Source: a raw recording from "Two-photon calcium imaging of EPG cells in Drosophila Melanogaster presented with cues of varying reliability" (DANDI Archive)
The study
The authors image EPG head-direction (compass) neurons in head-fixed Drosophila walking on an air-supported ball, with a visual stripe and/or wind as cues, to ask how cue reliability shapes the head-direction signal and how cues are combined and learned.

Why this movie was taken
It is one of many recordings across flies, not chosen for what it shows. Adult female fly 26 (60D05/GCaMP7f) sees a bright closed-loop stripe. Gain is normal until 19.8 s (about frame 61), then inverted (the stripe moves the wrong way when the fly turns) to the end. GCaMP7f brightens with calcium. The protocerebral bridge runs across the frame; each half maps the full circle of directions. Top: fluorescence, mean of 12 planes. Bottom: rise above each pixel's 20th percentile in this clip; leftover brain movement also shows there. 183 frames, 0 to 59.46 s, about 0.33 s apart, each averaging 3 volumes; in-plane motion corrected, smoothed, fixed contrast. The plane average hides depth; scale not recorded; view may be rotated or mirrored. Cumulative heading on the ball: 0° at 0 s, 304° at 9 s, 453° at 19.5 s, 1109° at 28.5 s, 1069° at 34.5 s, 2089° at 48 s, 2792° at 58.5 s.

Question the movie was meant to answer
Where in the bridge is EPG activity as the fly turns, and does its pattern or movement differ between normal and inverted gain?

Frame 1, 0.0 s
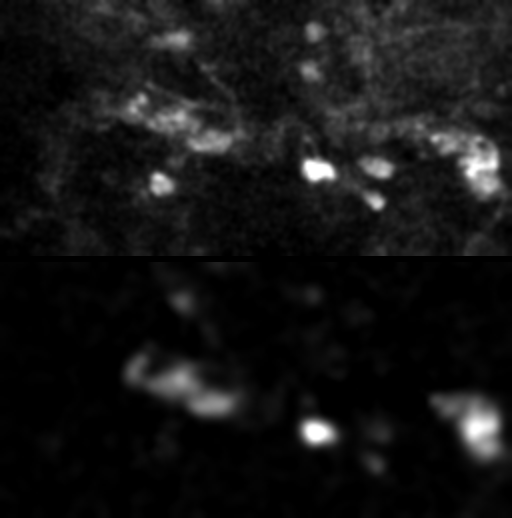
The EPG neurons form the fly's compass. From other work, each has its dendrites in one wedge of the ellipsoid body and sends an axon to one glomerulus of the protocerebral bridge. Local recurrent excitation and broad inhibition keep a single bump of activity in the ellipsoid-body ring, and because each half of the bridge maps the full circle, that bump appears here as two. Turning signals push the bump around, while visual ring neurons anchor it to the stripe through plastic inhibitory synapses. Inverting the gain at 19.8 s will set self-motion and vision against each other.

At the start, with normal gain, the compass already holds a localized heading signal. GCaMP7f reports raised calcium in one stretch of each half: a run of neighbouring glomeruli partway along one arm, and a stronger group at the lateral end of the other, with little activity between them. This fits one heading represented twice, the unequal brightness perhaps reflecting depth or labelling. The compact round spots off the bridge's line are probably EPG cell bodies. The one near the midline is well above its own baseline, so it may belong to a neuron in the current bump. One frame cannot show whether the bump follows the fly's turns.

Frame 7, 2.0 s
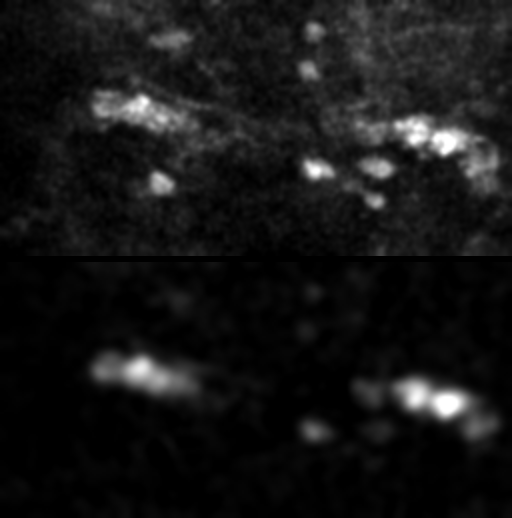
The compass is updating: both copies of the bump have slid along the bridge in the same direction, toward the lateral end of one half and toward the midline in the other. This matched movement is what one heading signal mapped twice should produce. Calcium falls in the trailing glomeruli as it rises in their neighbours, so activity is being handed on around the ring. Most of the shift comes in the first second; the bump then nearly holds before edging on by 2.0 s, as if a turn slowed and resumed.

From other work, PEN neurons carry turning signals from the bridge to neighbouring ellipsoid-body wedges and push the bump (PMC5440168). The moving stripe would pull the same way at normal gain, so the two drives cannot be separated here. The shift, roughly one to two glomeruli, reflects a real turn: heading rises 46° in the first 1.5 s, and the bump's own shift is of similar size.

The probable cell body near the midline dims steadily, supporting its membership in the earlier bump.

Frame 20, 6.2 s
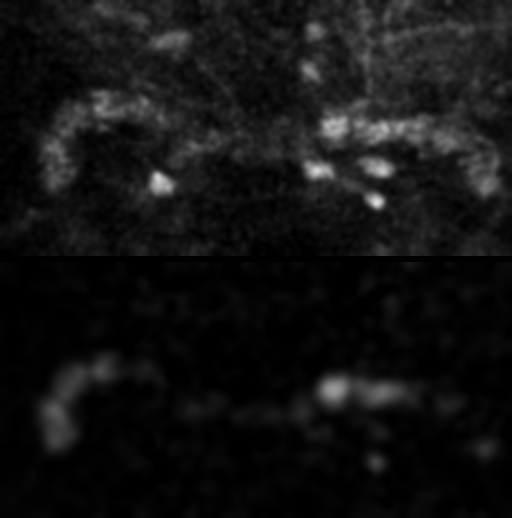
The compass heading signal moves on unsteadily, then weakens and spreads before a dimmer bump re-forms. Both copies advance together, slip back at about 3 s, then advance again by 3.9 s, the backward step probably being a brief reversal of the turn.

By 4.9 s, EPG calcium is low and spread over most of both halves, including the lateral end of one and the medial part of the other. A fast turn smeared by frame averaging and slow GCaMP decay could look like this, but heading rises only 53° between 3 and 4.5 s and 20° between 4.5 and 6 s. Unless quick back-and-forth turns cancelled, the fly was slowing. More likely, the ring's drive weakened with it, loosening the competition that normally keeps one bump.

At 6.2 s activity is concentrated again, farther along in the original direction, at the lateral end of one half and near the midline in the other. The bump has moved about 120° since 2.0 s, close to the fly's own turn, so the weak spell did not lose the heading. Inhibition has probably re-selected one heading, though peak calcium remains well below its 2.0 s level.

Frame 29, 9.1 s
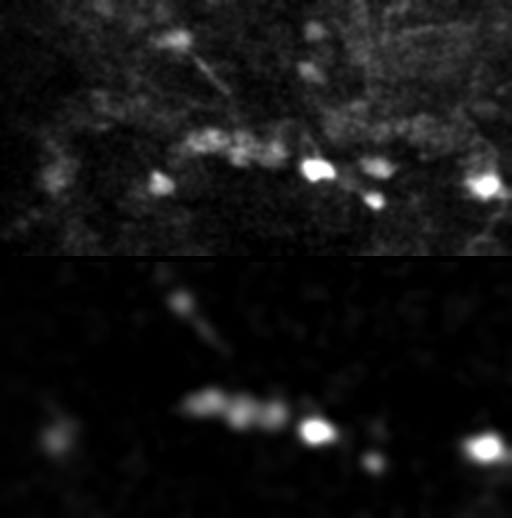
The compass heading has crossed the seam of the bridge map: each copy of the bump leaves one end of its half and re-enters at the other. From 6.5 to 7.8 s, calcium narrows to the last medial glomeruli of one half and the lateral end of the other, while the latter's medial glomeruli slowly rise. By 8.2 s the opposite lateral end lights abruptly; the old medial group is gone by 8.5 s, and the old lateral end fades. The fly turns almost steadily meanwhile, 56° from 6 to 7.5 s and 67° from 7.5 to 9 s. The slow handover and quick step therefore probably arise in the ring or its map, with ring neighbours inhibiting the old position once activity crosses.

The pattern now resembles that at 0 s, as expected if the bump has nearly circled the ring: it has moved about 290°, matching the 304° turned by 9 s. Peak calcium has also recovered, perhaps because turning adds PEN drive.

By 9.1 s a round spot far from the bridge brightens along with a thin neurite running toward it, supporting its identity as an EPG cell body recruited into the bump.

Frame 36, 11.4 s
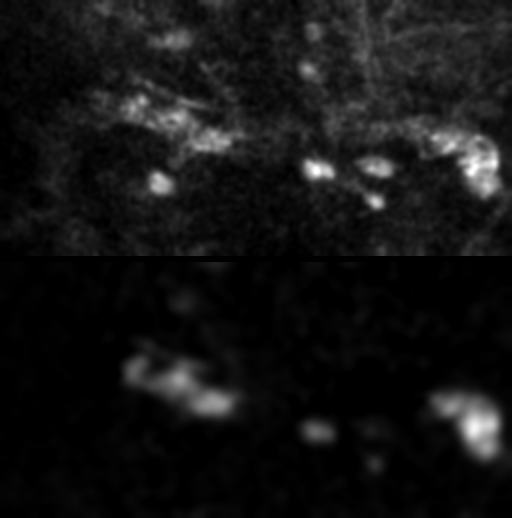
The compass carries the turn on a little further, then settles on a stable heading. Between 9.1 and 10.5 s both copies of the bump move on in the original direction: one shifts laterally along its arm as its medial glomeruli fall silent, while the other climbs from the lateral tip toward the midline. The tip then partly brightens again by 10.8 s, a small slip back, and the pattern barely changes to 11.4 s.

The fly has probably slowed or stopped turning, so PEN drive on the two sides evens out. Recurrent excitation, and the now steadier stripe, could each hold the bump in place. Each copy spans about three glomeruli, with a lower peak than at 9.1 s.

The cell body near the midline and the distant one with its neurite keep dimming while the bump holds. This suggests that their neurons have left the bump and that somatic calcium clears slowly. Thin processes beside the newly active arm brighten, probably neurites of recruited EPG cells.

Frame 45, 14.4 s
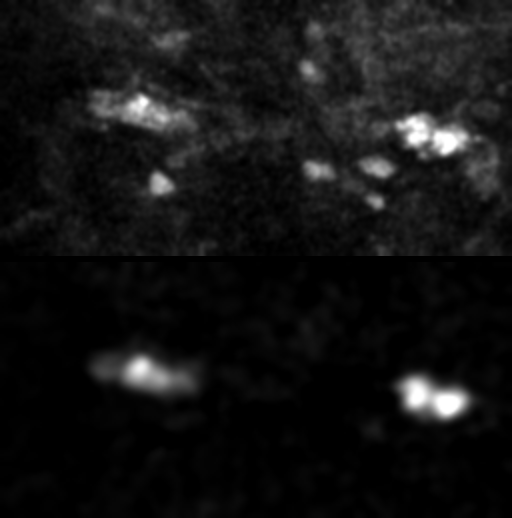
The compass is moving again, so the hold at 11.4 s was only a brief pause. Both copies of the bump advance about one to two glomeruli in the original direction, laterally in one half and from the lateral tip toward the midline in the other. Calcium rises in leading glomeruli while the trailing ones fade in place. The handover is gradual until 12.4 s, faster to about 13.4 s, then slow as the next medial glomerulus catches up with its neighbour.

The bump also sharpens: in the half where it began at the tip, two very active glomeruli replace a broader group, and the other copy brightens less. The turn is slow, about 28° between 12 and 13.5 s, well below the rate near 9 s, so strong PEN drive is an unlikely cause. A slow, steady heading gives recurrent excitation and inhibition time to sharpen the bump and blurs it less, although uneven labelling or depth probably contributes. Self-motion and stripe still agree, so either could be moving the bump.

The cell body near the midline reaches its baseline by about 13.1 s, well after its probable glomeruli went quiet, supporting slow somatic calcium clearance.

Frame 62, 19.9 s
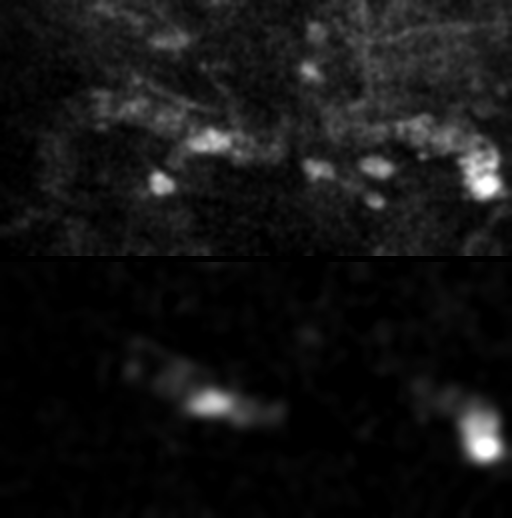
The compass carries the turn forward, holds, then reverses, all before the recorded gain switch. Until about 16.3 s both copies of the bump advance in the original direction, with calcium rising in a further medial glomerulus of one half and in lateral glomeruli of the other. The bump barely moves to 17.0 s and starts slipping back by about 18 s. The return is fast after 18.9 s, reaching the lateral tip of one half and more medial glomeruli in the other. Faint calcium left along the path just vacated fits slow GCaMP7f decay behind a quick handover.

The start fits the fly, which turns back about 20° between 16.5 and 18 s, shifting PEN drive to the opposite side. The rest does not: heading then rises 52° by 19.5 s while the bump keeps going backward by about 80°. Up to 16.5 s bump and heading had moved together, about 470° against 420°. The compass has thus slipped away from ball heading, unless a quick turn and return is hidden between heading samples.

The reversal precedes the 19.8 s gain switch, so inverted feedback cannot have started it, provided that the recorded switch time is exact.

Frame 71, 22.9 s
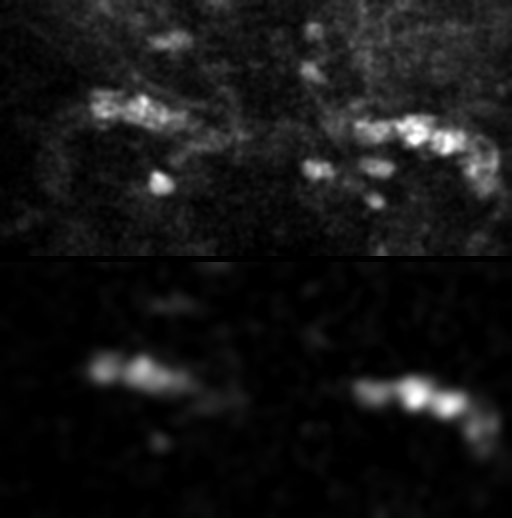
In the first three seconds of inverted gain, the compass keeps one mapped heading but loses touch with the fly's turn. The two bump copies slip a little further backward, recover, hold, then leap in the original direction. At 20.3 s calcium concentrates in the more medial glomeruli of one half and the extreme lateral tip of the other. It edges back by 20.9 s and changes little to 22.2 s. By 22.9 s both copies have advanced roughly two glomeruli, with the old tip only faintly active, probably residual calcium after a quick step.

The hold is not a pause in walking: the fly turns 169° between 19.5 and 21 s and 87° more by 22.5 s, about 150° of it while the bump stays put. PEN drive and the inverted stripe now push oppositely, and a standoff between them could pin the bump. The leap, about 90°, has the sign of the turn, as PEN drive would predict, but it could equally be the short way round to where the stripe has gone.

The probable cell body near the midline brightens from 20.6 s, just after the backward excursion, then fades, supporting its membership in glomeruli at that extreme and its lagging somatic signal.

The inversion has not visibly broken up the bump, as expected if recurrent excitation and inhibition sustain it.

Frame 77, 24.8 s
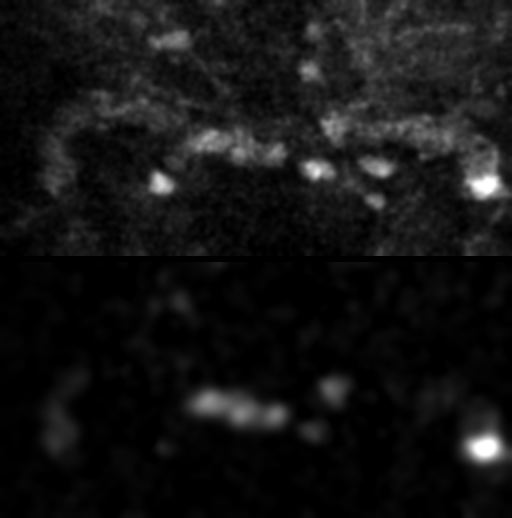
The compass reverses again: the bump first creeps, then sweeps backward to the seam of the bridge map. Until 24.2 s the trailing glomeruli slowly fade while the peak in one half settles nearer the lateral end. By 24.8 s that copy has collapsed onto the extreme lateral tip, and the other has jumped to its medial glomeruli. Weak calcium is also rising at the opposite lateral end and in the first copy's most medial glomeruli, where a bump crossing the seam backward should re-emerge.

The probable cell body near the midline starts to brighten again, as at the earlier backward extreme, strengthening its assignment to these glomeruli.

The fly is turning steadily in its usual direction: heading rises 83° from 22.5 to 24 s and 123° over the next 1.5 s. At normal gain that turn carried the bump forward; now the bump runs backward by about 110° after 24.2 s. This suggests that the inverted stripe is outweighing PEN drive. A counter-turn could explain the sweep only if it fell entirely between heading samples.

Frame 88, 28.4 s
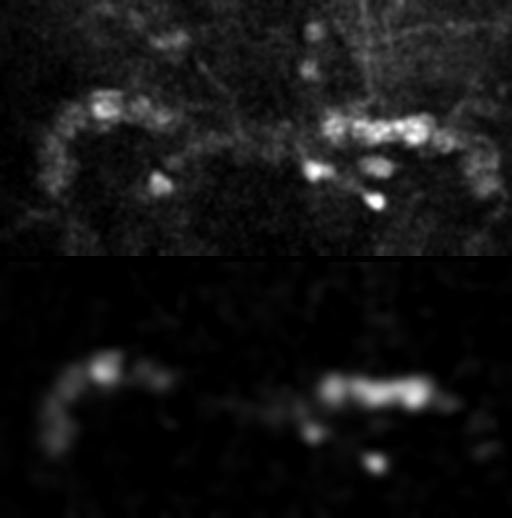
The compass carries its backward course across the seam of the bridge map, slowly at first, then in a quick step. From 24.8 to 26.8 s, calcium drains from the old lateral tip and the opposite half's medial glomeruli while it builds at the ends where each copy re-enters, with a small slip the other way near 26.3 s. The bump nearly holds until 27.8 s. By 28.4 s both copies have jumped on by roughly two glomeruli, one medially from its lateral end, the other laterally from the midline. Their broad trails probably reflect slow GCaMP decay and frame averaging.

The probable cell body near the midline peaks before a smaller neighbour, which brightens from about 26 s and stays bright, suggesting ordered recruitment of ring neighbours.

From 24.2 to 28.4 s the bump has gone backward by about 250° while heading rose by about 300°. It therefore follows the turn nearly one for one, but with its sign reversed, as the inverted stripe dictates and against PEN drive. Heading climbs evenly meanwhile, near 65° per second after 25.5 s, so the hold and step at the seam are not the fly pausing and turning. They belong to the ring, its map or the stripe's pull.

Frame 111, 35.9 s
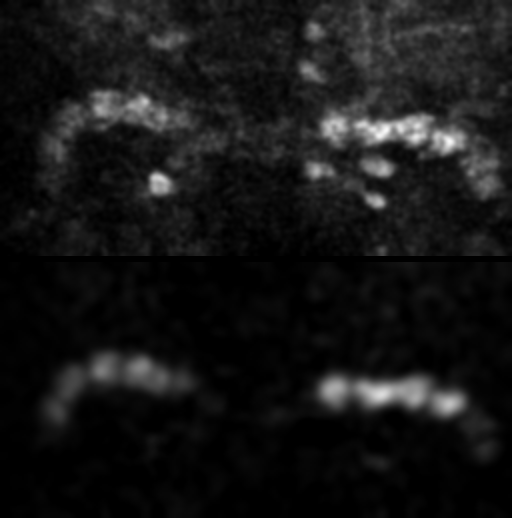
The compass stops its backward sweep and rocks about one region of the ring. Both copies of the bump advance slightly backward by 29.7 s, where GCaMP7f is most concentrated, return and broaden by 31.0 s, then swing about two glomeruli backward by 32.0 s, reaching the lateral glomeruli of one half and the medial ones of the other. They swing forward past their resting place by 32.7 s, settle, and swing backward again at 35.6 s. The copies move together, so this looks like one heading pulled to and fro.

The fly turns back and forth here: heading falls 41° from 28.5 to 30 s, rises 60°, falls 66° to 33 s, barely changes to 34.5 s, then rises 161° by 36 s. The later swings answer with reversed sign and some delay: backward at 32.0 s and 35.6 s around the two rises, forward by 32.7 s around the fall. That fits the inverted stripe rather than PEN drive, though the first small backward shift does not.

By 35.9 s activity spreads over four or five glomeruli per half with lower peaks, probably fast movement blurred by averaging, since the fly is now turning quickly.

Both cell bodies fade towards baseline, the smaller later, even as the bump returns. They therefore probably belong to glomeruli nearer the seam, their calcium clearing slowly.

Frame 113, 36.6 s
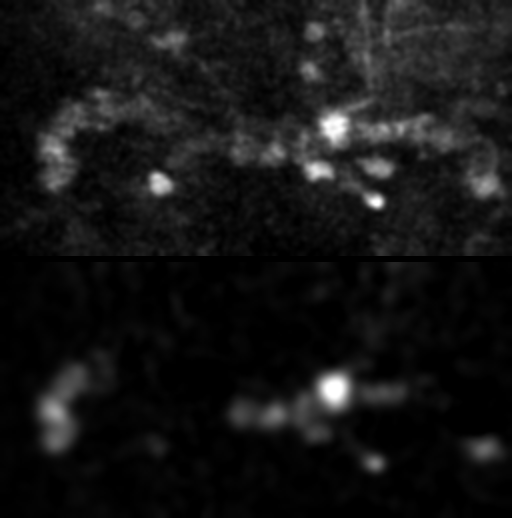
The compass leaves its broad state abruptly and concentrates at the seam of the bridge map, still as one heading. Within one frame, by 36.3 s, calcium collapses across the middle glomeruli of both halves and rises in one medial glomerulus of one half and the lateral end of the other. The medial one is very bright at once and stays so at 36.6 s, as if recurrent excitation and inhibition have sharpened the bump.

Glomeruli across the seam also light up: the innermost ones persist, but the opposite lateral tip flashes at 36.3 s and is already fading. The shortest path resembles the original-direction approach near 8 s, followed by a partial slip back. The broad activity at 35.9 s lies along that path, which favours it, but a fast backward sweep through that tip would also fit.

The smaller cell body brightens as at the earlier seam crossing, supporting its assignment there.

The fly is in a rapid turn, 161° between 34.5 and 36 s. A forward step would agree with PEN drive, or be a short-way jump to the stripe's new position; a backward sweep would be the stripe pulling the bump round. One frame interval cannot separate them.

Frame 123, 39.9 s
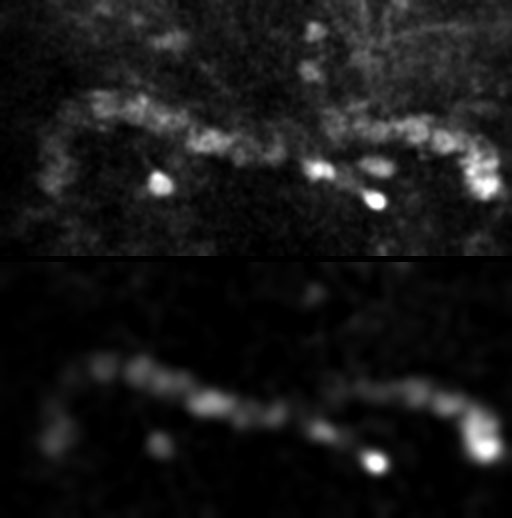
The compass holds for over two seconds while the fly keeps turning, then swings most of the way around its map in about a second. From 36.6 to 38.9 s both copies of the bump stay at the lateral end of one half and the innermost glomeruli of the other, while the very active innermost glomerulus dims slightly. Heading rises about 150° over those seconds, so this is a stuck bump rather than a resting fly. Opposed PEN drive and inverted stripe, balanced by recurrent excitation, could hold it.

By 39.2 s both leading edges advance backward, and by 39.9 s one copy reaches the opposite lateral tip and the other lies among medial glomeruli. Calcium trailing along both arms supports a sweep through the intervening headings rather than a jump the shorter way. The fly is still turning in its usual direction, so the sweep runs against PEN drive, and is faster than the turn, as if the bump were catching up with the inverted stripe.

The smaller cell body brightens throughout the hold and stays bright after the bump leaves, supporting its assignment near the seam and slow somatic calcium clearance. A round body near the fainter half, quiet until now, also brightens from about 37 s and keeps its calcium as the bump moves, so it is not simply tied to bump position.

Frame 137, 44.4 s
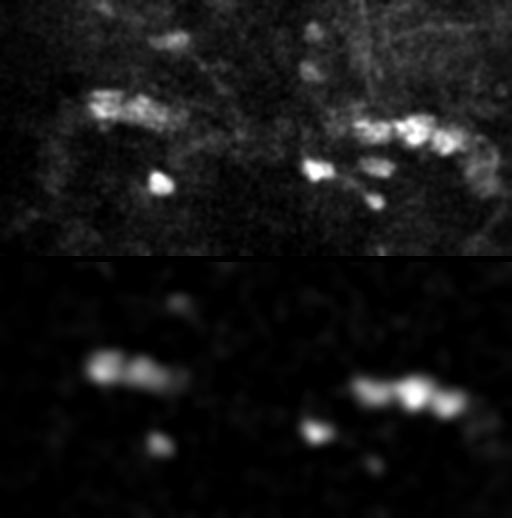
The compass sticks again for about three seconds, then makes a large step in the original direction. By 40.5 s the sweep's trail has cleared, leaving calcium at one lateral tip and the other half's medial glomeruli. The tip copy broadens only slightly toward the midline until 43.1 s. By 43.8 s both copies are moving on, with fading calcium behind them, and by 44.4 s they form compact bumps about three glomeruli farther along. Recurrent excitation and inhibition evidently still keep one heading despite conflicting cues.

The fly does not pause: heading rises 194° between 40.5 and 43.5 s while the bump creeps barely 30° forward. It then rises only about 50° in the next 1.5 s, during which the bump steps forward by about 140°, with intermediate glomeruli lit and the seam dark. PEN drive alone would not give so large a step. The stripe has meanwhile gone so far backward that its position lies nearer by the forward route, so this is probably a short-way jump that restores the bump to the stripe.

The cell body near the midline and the distant one with its neurite brighten during the hold, then dim as the bump leaves, strengthening their assignment to these glomeruli. The smaller one decays over seconds, as expected after the bump left the seam.

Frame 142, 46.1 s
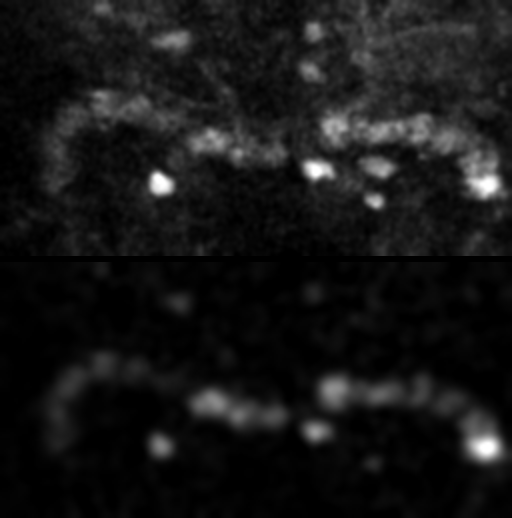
The compass holds its heading for about a second, then swings rapidly backward to the seam of the bridge map. Until 45.4 s both copies of the bump stay put, with only faint calcium creeping ahead in the original direction. At 45.7 s GCaMP7f rises on the opposite flanks. By 46.1 s one copy is concentrated at the lateral tip of the brighter half and the other on the medial glomeruli of its partner. That is at least three glomeruli, or about 135° if each spans 45°, within two frames.

The old positions keep dim calcium, probably slow decay. The brighter half's innermost glomerulus also strengthens, and the opposite lateral arm rises weakly, as expected if the bump is starting to re-enter across the seam.

The cell body near the midline stops dimming and brightens as the bump returns, supporting its assignment.

The fly makes one of its fastest turns here, in its usual direction: heading rises 193° between 45 and 46.5 s. The bump's sweep is of similar size and opposite sign, so the inverted stripe, not PEN drive, is carrying it, and no counter-turn is needed.

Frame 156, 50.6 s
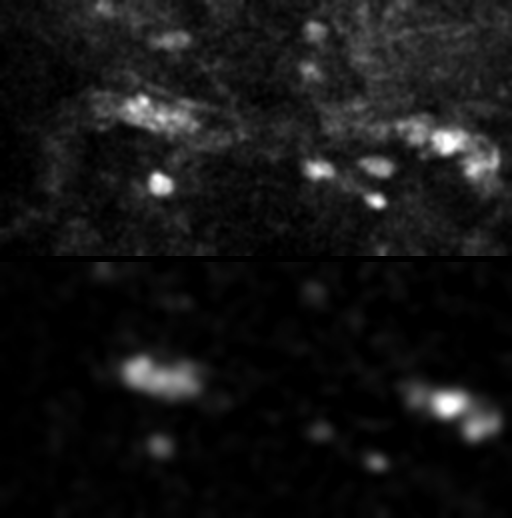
The compass creeps backward across the seam of its map, holds, then sweeps on backward around most of the ring before drifting slightly forward. From 46.1 to 48.4 s calcium drains from the brighter half's lateral tip and the partner's medial glomeruli, while it builds in the partner's lateral tip and persists in the brighter half's innermost glomerulus. This pattern holds to 49.0 s. At 49.3 s dim calcium spreads along both whole arms, including middle glomeruli that were dark a frame earlier. By 49.7 s both copies have re-formed well away from the seam, and by 50.6 s they have moved about another glomerulus in the original direction and sharpened.

The brief lighting of the middle glomeruli at 49.3 s favours the long backward route over the short way forward, though a single averaged frame cannot prove it. The turn agrees: heading rises 147° between 48 and 49.5 s. It then falls about 20° by 51 s, when the bump drifts forward. Both signs are those of the inverted stripe.

The cell body near the midline brightens first, and its smaller neighbour follows as the seam is reached, repeating the 28.4 s order and supporting their assignments. The map stays largely single, so inversion seems to affect the bump's movement more than its form.

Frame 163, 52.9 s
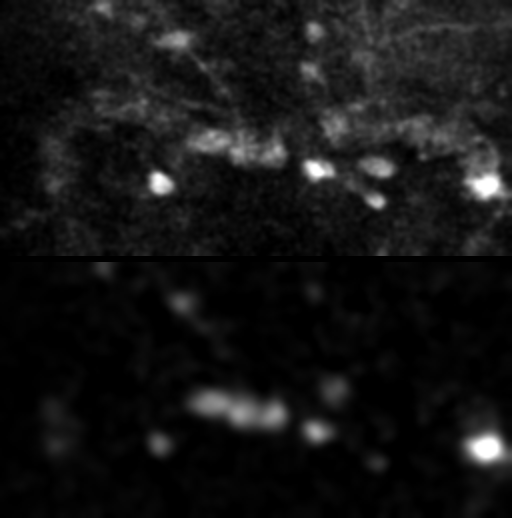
The compass first finishes its forward move, then swings quickly backward toward the seam. From 50.6 to 51.6 s both copies of the bump edge on in the original direction, by about one glomerulus: a more medial glomerulus of the brighter half becomes as active as its neighbour while the lateral one falls silent. By 52.3 s both have turned back, and by 52.6 s calcium is packed into the brighter half's extreme lateral tip and spread over its partner's medial glomeruli. Dim activity across intermediate glomeruli at 52.3 s supports a handover between neighbours rather than a jump.

The brighter half's innermost glomerulus, and later faintly the partner's lateral end, rise too, consistent with activity beginning to re-enter across the seam.

The cell body near the midline and the distant one with its neurite brighten clearly only by 52.9 s, again lagging their probable glomeruli.

Heading had dipped by 51 s, when the bump was edging forward, and rises 95° by 52.5 s as the bump swings backward. The change of direction therefore follows the fly's own change of turn with its sign reversed, as the inverted stripe predicts, rather than a shifting balance between cues.

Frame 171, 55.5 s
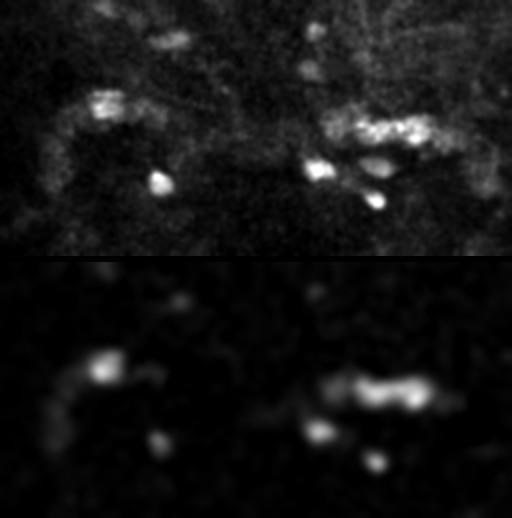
The compass carries its backward course right across the seam of the bridge map, slowly, then in a quick step. After a slight broadening in the original direction at 53.3 s, calcium drains from the brighter half's lateral tip and its partner's medial glomeruli while it builds in the brighter half's innermost glomerulus and the partner's lateral end. That handover lasts until 54.6 s. By 55.2 s both copies have moved on, one laterally from the midline and the other medially from its tip. By 55.5 s they are compact and brighter, probably because recurrent excitation and inhibition have re-sharpened the bump.

The cell body near the midline peaks first and its smaller neighbour just after it, the order seen at 28.4 and 50.6 s.

Since about 52 s the bump has gone backward around much of the ring, roughly 280°, while heading rose about 250°. The fly turns evenly throughout, 100° from 52.5 to 54 s and 111° over the next 1.5 s, with no sign of a counter-turn. The bump is therefore following the inverted stripe nearly one for one, against PEN drive. Its slow crossing and quick step again come from the ring, its map or the stripe's pull, not from the fly's pace.

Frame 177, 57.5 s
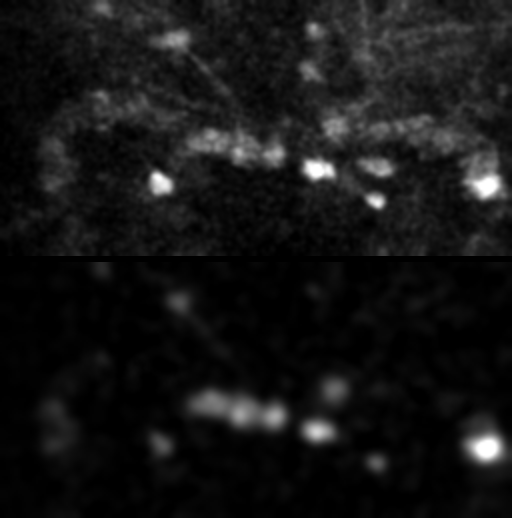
The compass completes a full backward circuit of its map: both copies of the bump return to about where they were at 52.6 s. They barely move until 56.2 s, then sweep roughly four glomeruli in just over a second, to the brighter half's lateral tip and its partner's medial glomeruli. Intermediate glomeruli light in sequence, so the direction is clear. Activity is long and dim at 57.2 s, probably from slow GCaMP decay behind a fast bump, then compact by 57.5 s. The brighter half's innermost glomerulus is already rising, consistent with the next seam crossing.

The cell body near the midline and the distant one with its neurite brighten again while the smaller one fades, as on the last circuit.

Over this circuit, 52.6 to 57.5 s, heading rises about 380°, just over one turn, and steadily at 1.5 s resolution. The bump goes round once, by about the same angle, in the opposite sense. Compass and fly thus rotate one for one with the sign reversed, as a bump locked to the inverted stripe should. PEN drive alone would have sent it forward, so vision is overriding self-motion here.

